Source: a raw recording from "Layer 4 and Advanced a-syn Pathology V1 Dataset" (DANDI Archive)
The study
The authors inject alpha-synuclein preformed fibrils, which seed Lewy-like aggregates, into mouse primary visual cortex (V1) and image neuronal calcium there in vivo, in layer 4 at 3-6 months after injection and, in other mice, at an advanced stage of pathology.

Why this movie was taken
It is one of many recordings collected to follow neuronal activity, and was not chosen for what it shows. Live Scnn1a-Cre:GCaMP8s mouse 1161, V1, 3 months after injection; the file does not say whether it got fibrils or was a control. Two-photon imaging of GCaMP8s, targeted mainly to layer 4 excitatory neurons: brighter when they fire; it does not label aggregates. The run is labelled DG, read as drifting gratings; stimulus times are not stored. Left: fluorescence, fixed contrast. Right: same field, dF/F above each pixel's 30th percentile in this clip, 0% (black) to +115% (white); fine speckle is noise, embossed edges are tissue motion. Excerpt of raw frames 240-839 of 1500 at 10 Hz, 4 averaged per frame (0.4 s apart, 59.6 s); brief events are blurred. Frames rigidly aligned and smoothed; bleaching not corrected. Depth and scale not recorded; picture may be rotated or mirrored.

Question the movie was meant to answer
Which labelled cells or processes, if any, change in calcium signal during the visual stimulation run, when, and are changes isolated or shared across the field?

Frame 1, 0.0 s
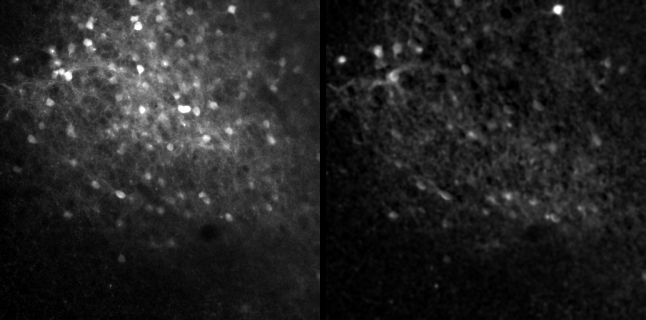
These are mainly layer 4 excitatory neurons of mouse V1, the main cortical targets of visual thalamic axons, which relay excitation to other layers and to one another. When such a cell fires, calcium enters through voltage-gated channels and binds GCaMP8s, so its fluorescence rises within tens of milliseconds and decays more slowly as calcium is pumped out. In healthy V1, drifting gratings usually recruit subsets of cells tuned to orientation and direction. The run asks who responds here and whether they respond together; fibril-seeded synuclein could disturb this through synapses or excitability, but this animal's treatment is unknown.

Dozens of labelled somata sit in a mesh of dendrites and axons, with dark gaps that are probably unlabelled cells or vessels. Resting brightness mixes expression with calcium, and many of the brightest somata show little dF/F now. Strong activity is sparse: one isolated soma is more than 100% above its own baseline, and two somata near the opposite margin are up by 85-90%. Between them, a small hub and the branching processes around it are also raised, probably dendrites carrying calcium, though which soma owns them is unclear. The surrounding neuropil is modestly raised, by about 12-15% across the field, so local and shared activity coexist. Without stimulus times, either could be evoked or spontaneous.

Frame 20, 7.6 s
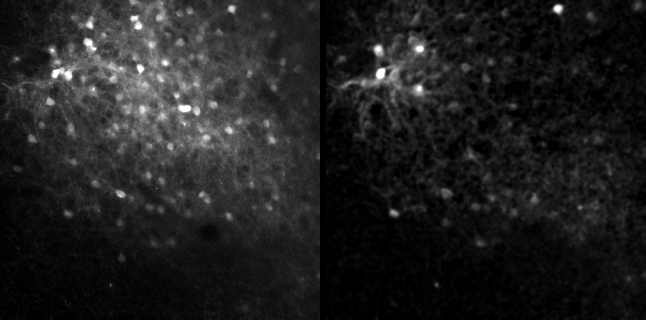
The layer 4 population alternates between shared neuropil rises and local activity, ending with a cluster of active neurons. Neuropil falls about 10% below baseline by 2.4 s, climbs to about 24% above it at 4.0-4.8 s, and is back near baseline by 6.4 s. Most somata rise with it and none visibly dims, which a mere change of focal plane would not produce, so this is probably a shared volley in labelled axons and dendrites, driven visually or by arousal.

Within the cluster, neurons keep different timing. One marginal soma is intense at 0.4-1.2 s, fades, returns at 4.4-4.8 s, fades again and is back at 7.6 s, as expected from separate bursts with clearance between them. A second appears by 4.0 s and stays raised, suggesting repeated firing, whereas two others become intense only at 7.2-7.6 s. The branching processes shine at 0, 4.0 and 7.6 s; at 4.0 s the soma beside their hub is dark, so they probably belong to another cell. The isolated soma stays high throughout, even at the shared trough, probably from sustained firing or calcium retention.

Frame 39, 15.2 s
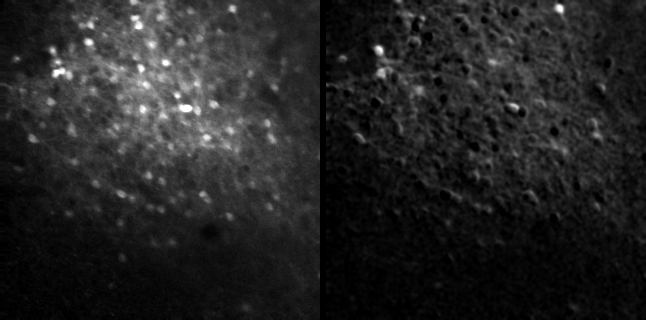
The layer 4 population keeps a small group of neurons active for several seconds, each with its own timing, rather than firing together. In the cluster, one soma stays strongly raised to 14.0 s and is still clearly up at 15.2 s, suggesting repeated spiking. Two others remain high to about 12.8 s, then fade by 14.0 s, as expected if firing stops and calcium is pumped out. Another soma beside the cluster joins by 11.2 s.

The branches shine again at 10.0 and 11.2 s around a small hub next to a soma that dims, and that soma recovers by 12.4-12.8 s as they fade. A distant small spot partly follows the branches, so small focal shifts may alternately favour the hub and the soma.

Neuropil rises broadly at 8.8 and 12.8 s, each about 20% above baseline and 4 s apart, as was the earlier rise at 4.8 s. The drop at 14.0 s is also shared, and somata are crisp then, so it is more likely a fall in calcium than a loss of focus. At 15.2 s, blurred fine processes and paired light-dark soma edges do indicate brain motion, possibly from the mouse moving, so apparent new responses in that frame are not reliable.

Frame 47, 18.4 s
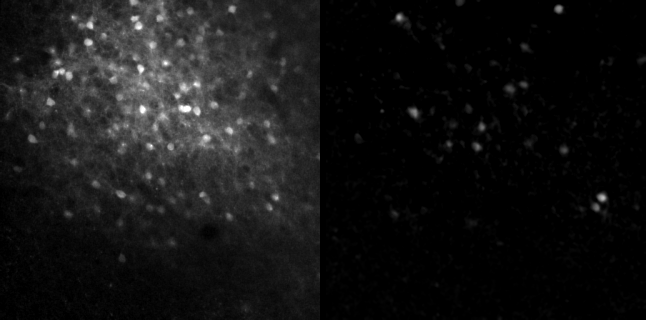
The layer 4 population passes activity from one small set of neurons to another rather than firing as a whole. The two strongly raised somata of the earlier cluster stay high to 15.6 s but are near the neuropil level by 16.4 s, so their firing has probably stopped, though tissue motion may exaggerate the speed. As they fade, a soma closer to the centre takes over: it rises by 15.6 s, strengthens to more than 110% at 17.6 s and is still raised at 18.4 s, suggesting repeated firing. Another peaks at 15.6 s and declines over about 3 s. By 16.4 s a soma at the opposite margin rises strongly beside a weaker neighbour, and both stay raised to 18.4 s; shared input or spillover of fluorescence could explain the pairing. A central group emerges from about 17.2 s and another soma joins by 18.0 s, as different gratings might recruit differently tuned cells, but spontaneous activity fits too.

Neuropil is broadly raised from 14.8 to 17.6 s, partly in blurred frames, then falls to baseline by 18.4 s. Cells are already crisp again at 17.6 s, before most of that fall, so loss of calcium explains it better than refocusing. The isolated soma remains raised but has begun to fade.

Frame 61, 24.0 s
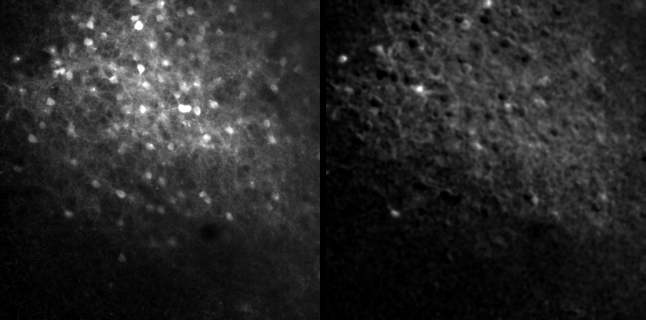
The central group and the late pair quiet down, and the most persistent cell finally lets go. Neuropil and most somata fall together to a trough at 19.2-19.6 s, about 14% below baseline, with cell outlines crisp, so calcium has probably dropped across the population. Identities still separate the cells: one central soma is clearly raised again at 20.4 and 21.2 s, and the stronger member of the pair outlasts its neighbour, so their firing is not locked together. The isolated soma declines smoothly, from nearly 60% at 18.4 s to about 17% by 21.6 s, and is lost against the neuropil by 23.2 s, as expected if firing waned and calcium was cleared.

One soma of the early cluster is weakly active again around 22.4 s, while a peripheral one is raised at 20.4 s and again at 24.0 s.

Neuropil rises briefly at 20.8 s, then more strongly at 24.0 s, 24% above baseline. Soma edges look embossed, so the brain has shifted slightly, but somata rise with the neuropil rather than dimming, so movement alone is a poor explanation. Another early-cluster soma jumps from about 20 to nearly 100% between 23.2 and 24.0 s, probably a fresh burst. Arousal, locomotion or a grating could supply the shared input.

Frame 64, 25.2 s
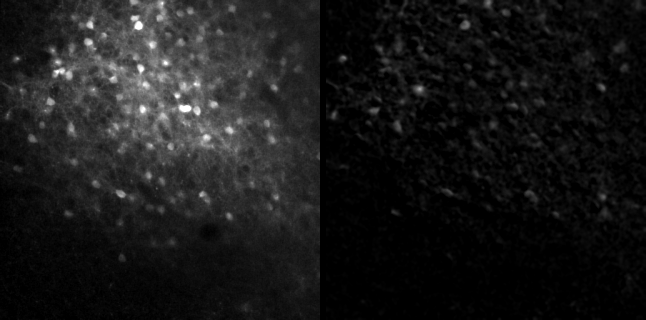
The broad rise in the layer 4 field ends abruptly while a few cells follow their own courses. Neuropil stays about 20% above baseline to 24.8 s, then drops to within 4% of it by 25.2 s. A shared volley of input that stopped could let axons and dendrites clear calcium this fast. Somata that look dark against the raised neuropil are simply less raised than their surroundings, and they do not brighten as it falls, as a shift of focal plane would tend to make them do. The shared rise is therefore probably mostly calcium, although slightly embossed edges mean movement has not vanished.

Differently timed single cells add local activity. One soma in the sparse zone fades steadily from 24.0 s, as expected if firing stops. Another, at the opposite margin, peaks at 24.4 s and then weakens, consistent with a brief burst, while a third stands out only at 24.8 s. The early-cluster soma that burst at 24.0 s stays near 90% to 24.8 s and is still about 50% up at 25.2 s, so its calcium outlasts the neuropil's.

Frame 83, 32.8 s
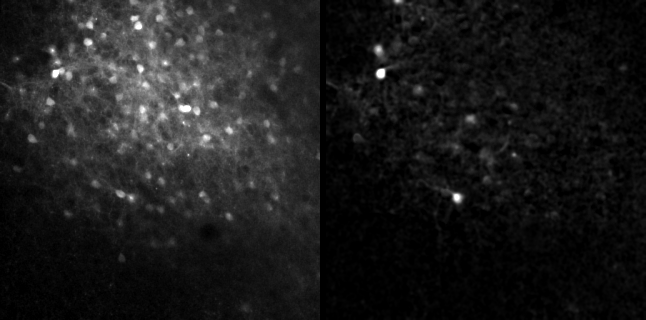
Layer 4 activity gathers in a few neurons at one margin of the labelled patch, then one of them comes to dominate. By 28.8 s three marginal somata are raised; the strongest fades by 30.4 s and is lost by 31.6 s. A fourth, one of the early cluster, is moderately raised before, jumps to more than 110% at 29.6 s and is intense to 32.8 s, suggesting sustained or repeated spiking. A thin process from it is also raised, probably a dendrite carrying calcium. One early neighbour is raised again at 32.8 s while the other is not, so these cells are not locked together.

Far from this group, a soma appears between 32.0 and 32.8 s, probably a fresh burst; a fine streak beside it may be its dendrite or only the edge of a bright neighbour. The early-cluster soma that burst at 24.0 s remains distinct through the field-wide low at 30.4 s, so it is truly active.

Neuropil holds a moderate plateau from 27.6 to 29.6 s, dips by 30.4 s and peaks at 31.6 s. That last frame is blurred and some somata recover brightness just after it, so movement probably inflates the peak, though neuropil is still raised once the image is sharp.

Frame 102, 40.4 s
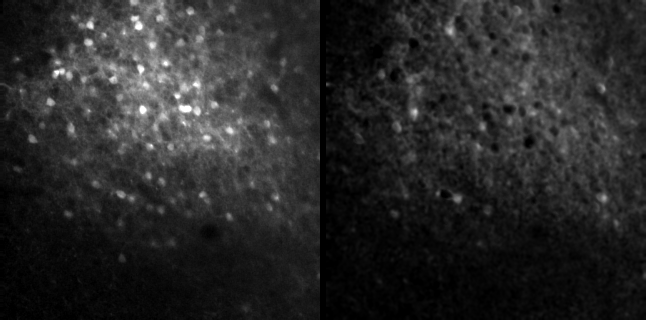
Two distant layer 4 neurons now rise and fall roughly together, a hint of shared drive that earlier cells did not give. The dominant marginal cell and the lone far soma are both bright at 32.8 s, weaker at 34.0 s, nearly lost at 35.2 s and intense again at 36.8 s. The far soma then fades, while the marginal cell holds to about 39.2 s before dropping by 40.0 s. Both are already low at 34.4-34.8 s, when the image is sharp, and both stand out at the field-wide low of 38.0 s, so these are probably two bursts separated by clearance. Their peaks are 4 s apart, the spacing of several earlier neuropil rises, so a shared visual drive is plausible, though a state change or coincidence also fits. The marginal cell's active neighbour does not return strongly, so the drive is selective.

Other somata join briefly, some at 35.6 s and two more at 38.8 s, and one of these is up again at 40.4 s. Neuropil rises broadly at 36.8, 38.4 and 40.4 s. Somata that look dark then are raised less than their surroundings rather than dimmed, so these rises are probably shared calcium, with some blur at 38.8-40.0 s.

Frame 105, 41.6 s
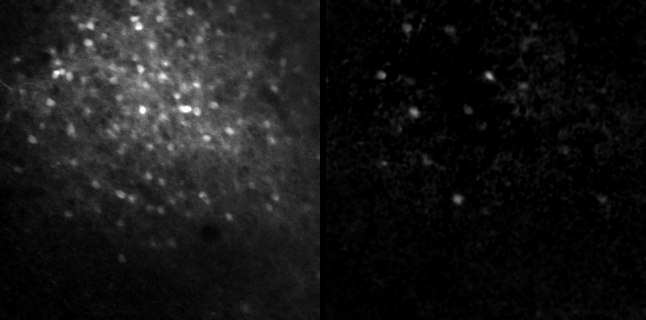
A few layer 4 neurons hold or raise their calcium while the surrounding neuropil loses its signal, so their activity is local as well as shared. The clearest is a central soma, faintly raised at 40.4-40.8 s and stronger through 41.6 s as everything around it darkens. Falling neuropil cannot explain that rise, so it is probably a burst. The two distant cells that peaked together at 32.8 and 36.8 s return together once more, both near 70% at 40.8 s and near 30% by 41.2 s, a third weaker coincidence after another 4 s. Another soma, already raised at 40.4 s, is strongest at 40.8-41.2 s and persists at 41.6 s, suggesting continued firing or incomplete calcium clearance. Timing still differs: another central soma peaks near 41.2 s and dims, while one toward the opposite margin fades by 41.6 s.

Neuropil is still about 20% above baseline at 40.8 s, then collapses to near baseline within 0.8 s. No soma brightens as it falls, so the collapse looks like the end of shared input and clearance of its calcium rather than the tissue shifting back into plane.

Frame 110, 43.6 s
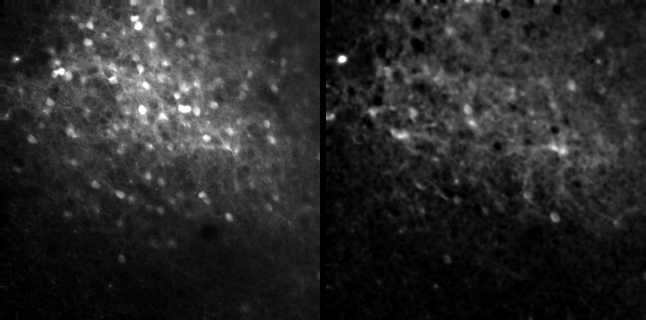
The layer 4 neurons that outlasted the last neuropil collapse now go quiet, and a new field-wide rise with a different set of bright cells replaces them. The central soma that burst at 41.6 s is still clear at 42.0 s, falls by about half by 42.4 s and is only faint against the returning neuropil at 42.8 s. Its companions weaken with it, consistent with firing stopping and calcium being cleared.

One far marginal soma, faint at 42.0 s, brightens steadily from 42.8 s to become the strongest signal by 43.6 s, suggesting repeated spiking. A central soma that had nearly faded recovers with a close neighbour, possibly through shared input or spillover.

Neuropil climbs from below baseline to about 24% above it over the same 1.2 s, peaking again near the 4 s spacing of the previous rises. Most somata rise with it, so shared calcium probably dominates. Blur at 43.2 s and newly sharp fine processes show that the tissue also moves, so the branched hub that shines at 43.6 s is not secure firing, and focus may slightly exaggerate the marginal cell's gain.

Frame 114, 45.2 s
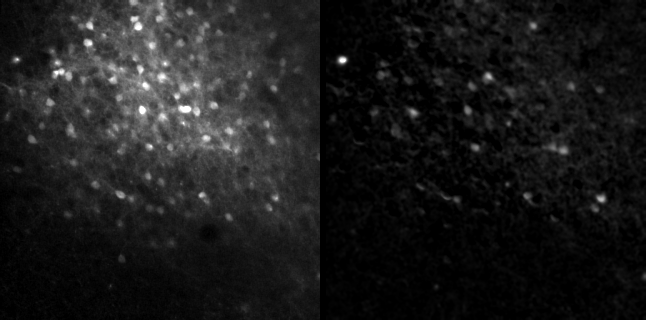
Several layer 4 neurons keep their calcium high while the shared neuropil signal fades, so local activity again outlasts the field-wide rise. The far marginal soma stays intense through the collapse at 45.2 s, supporting real, probably repeated spiking over a mere focus effect. A soma at the opposite margin, only moderately raised at 44.0 s, jumps by 44.4 s and remains bright, suggesting a fresh burst; it was also active around 24.4 and 40.4-40.8 s. A central soma emerges at 44.4 s and strengthens as the neuropil darkens, whereas another, clear by 44.4 s, weakens somewhat but survives.

The persistent central soma outlasts its close neighbour, which is lost by 44.0 s, so simple spillover from that soma is a poor explanation for their pairing; brief input or a focus shift fits better. The hub dims but persists as compact bright spots beside a soma that was active near 16 s, making some true activity there likely. Neuropil falls from about 20 to 7% above baseline between 44.8 and 45.2 s. Outlines sharpen in the same step and a minority of somata brighten, so the tissue refocuses, but most somata do not, so calcium clearance probably accounts for much of the drop.

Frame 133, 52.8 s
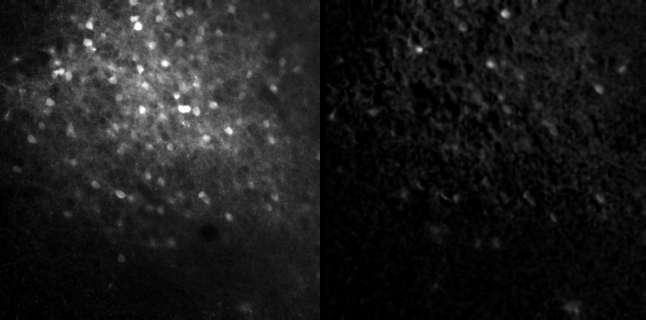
The layer 4 field hands activity from one marginal neuron to another, with a near-complete lull between them. The far marginal soma stays intense through both the low neuropil at 46.4 s and the rise that peaks at 48.0 s, supporting sustained or repeated spiking, then falls almost to baseline by 50.4 s. Its opposite-margin counterpart is already lost by 46.4 s, consistent with a shorter burst. The compact hub spots survive that first trough, strengthening the case for real local activity, but are gone by 50.4 s.

The lull takes in nearly every cell, and neuropil swings from 24% above baseline to about 17% below it. Cell outlines are crisp at the low point, so ended input and calcium clearance explain it better than focus. Out of this silence, a soma at another margin becomes intense between 50.4 and 51.2 s while the field remains dark, probably a fresh local burst; it weakens by 52.8 s. Two other somata, raised at 48.8 s and weak or absent at 51.6 s, return at 52.4-52.8 s as neuropil rises again, 4 s on. They may share its input, though embossed soma edges mean movement may contribute.

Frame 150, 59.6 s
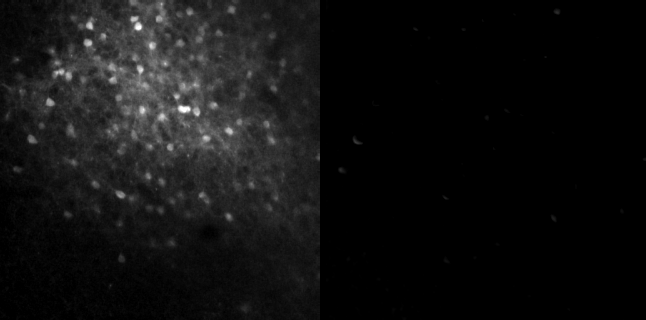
The layer 4 population ends in near quiet after one more shared rise, with a few cells active on their own schedules. Almost everything is low at 54.0 s, then neuropil rises to about 14% above baseline at 55.2 s and stays up to 56.8 s. Two sparse-zone somata stand out at 55.2 s, but their bright edges and the branches emerging at 56.0 s suggest tissue movement contributes. One soma raised at 52.8 s and absent at 54.0 s is raised again by 54.8 s and reaches more than 100% at 56.8 s, 4 s after its previous peak. It is still bright at 57.2 s when the neuropil has fallen to baseline, good evidence of a genuine burst. One of the sparse-zone somata, now paired with a neighbour, also remains raised then.

By 58.4 s only several central somata are weakly raised, and by 59.6 s nearly all are below baseline. Halted firing and calcium clearance probably explain this, as in the earlier shared troughs, although bleaching could deepen it a little. Overall, strong changes in somata are sparse and mostly differently timed, but they ride on a shared neuropil signal that has kept returning about every 4 s. That regularity favours a common timed drive, probably the gratings; visual tuning remains unproven.

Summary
Layer 4 excitatory neurons in V1 receive visual thalamic input and excite other layers and one another. Their spikes let calcium in, which GCaMP8s reports as a brightening that fades as calcium is cleared. Over this minute two kinds of activity overlapped. Strong somatic changes were sparse, with changing small sets of neurons raised. One isolated soma stayed high from 0 to about 17 s, then faded over the next 4-5 s. A marginal cluster was active from about 4 to 15.6 s, then other somata, including a separate pair and a central group, from 15.6 to 18.4 s. Two distant cells brightened together at 32.8 and 36.8 s, and more weakly at 40.8 s. A far marginal soma, already raised at 0 s, was intense from about 43 to 49.6 s, and others followed at 50.8 and 56.8 s. Beneath them, neuropil rose and fell across the whole field, by roughly a third from low to high, in a 4.0 s rhythm, for example at 4.8, 8.8, 24.0, 36.8, 40.4, 44.0 and 48.0 s. Movement blurred some frames but does not follow this rhythm. By 59.6 s nearly everything was below baseline.

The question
Partly answered. Individual somata clearly change calcium, mostly in isolation or small groups and at different times: 18.4 s (pair and central group) and 32.8 s (two distant cells) show this well, and at 45.2 s a marginal soma stays bright after a shared rise collapses. Neuropil changes are shared across the field and are probably neuronal: somata mostly rise with them, the increments are largest where labelled tissue is dense, and in-plane displacement has no 4 s component. The same 4.0 s rhythm dominates recordings from three other mice in this grating run, so it is probably the stimulus schedule. In layer 2/3 of mouse V1, neuropil answers gratings more reliably than neighbouring cells (PMC5519560), which fits. Stimulus times are not stored, so the link is inferred, and the movie cannot reveal tuning. Individual dendrites or axons are less secure, because some appear with movement. With treatment unknown and no aggregate label, it says nothing about synuclein effects.

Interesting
1. One isolated soma stays strongly raised for about 17 s, through field-wide lows, then fades smoothly. This could be sustained firing, slow calcium clearance or unusual excitability. I am fairly sure of the persistence, but not of its cause. Targeted electrical recording with calcium imaging would separate firing from clearance; aggregate staining afterwards could test a link to pathology.

2. Two distant neurons share three peaks 4 s apart, the last one weak, while an active neighbour of one does not return strongly. They may share tuning or selective input, or simply both follow the shared rhythm. My confidence is low with three peaks. Repeated gratings with logged times, tuning curves and trial-shuffled correlations would test it.

3. The shared neuropil signal keeps a steady 4.0 s beat with stable phase for the whole minute, while few somata repeat on every beat. Common visual input with sparse, selective or variable spiking would do this; small movements locked to the stimulus could add to it. I am fairly confident that the beat is externally timed, less so of how much is thalamically driven local activity. Stimulus logs, blank trials and a calcium-insensitive marker, with running and pupil tracking, would separate these.

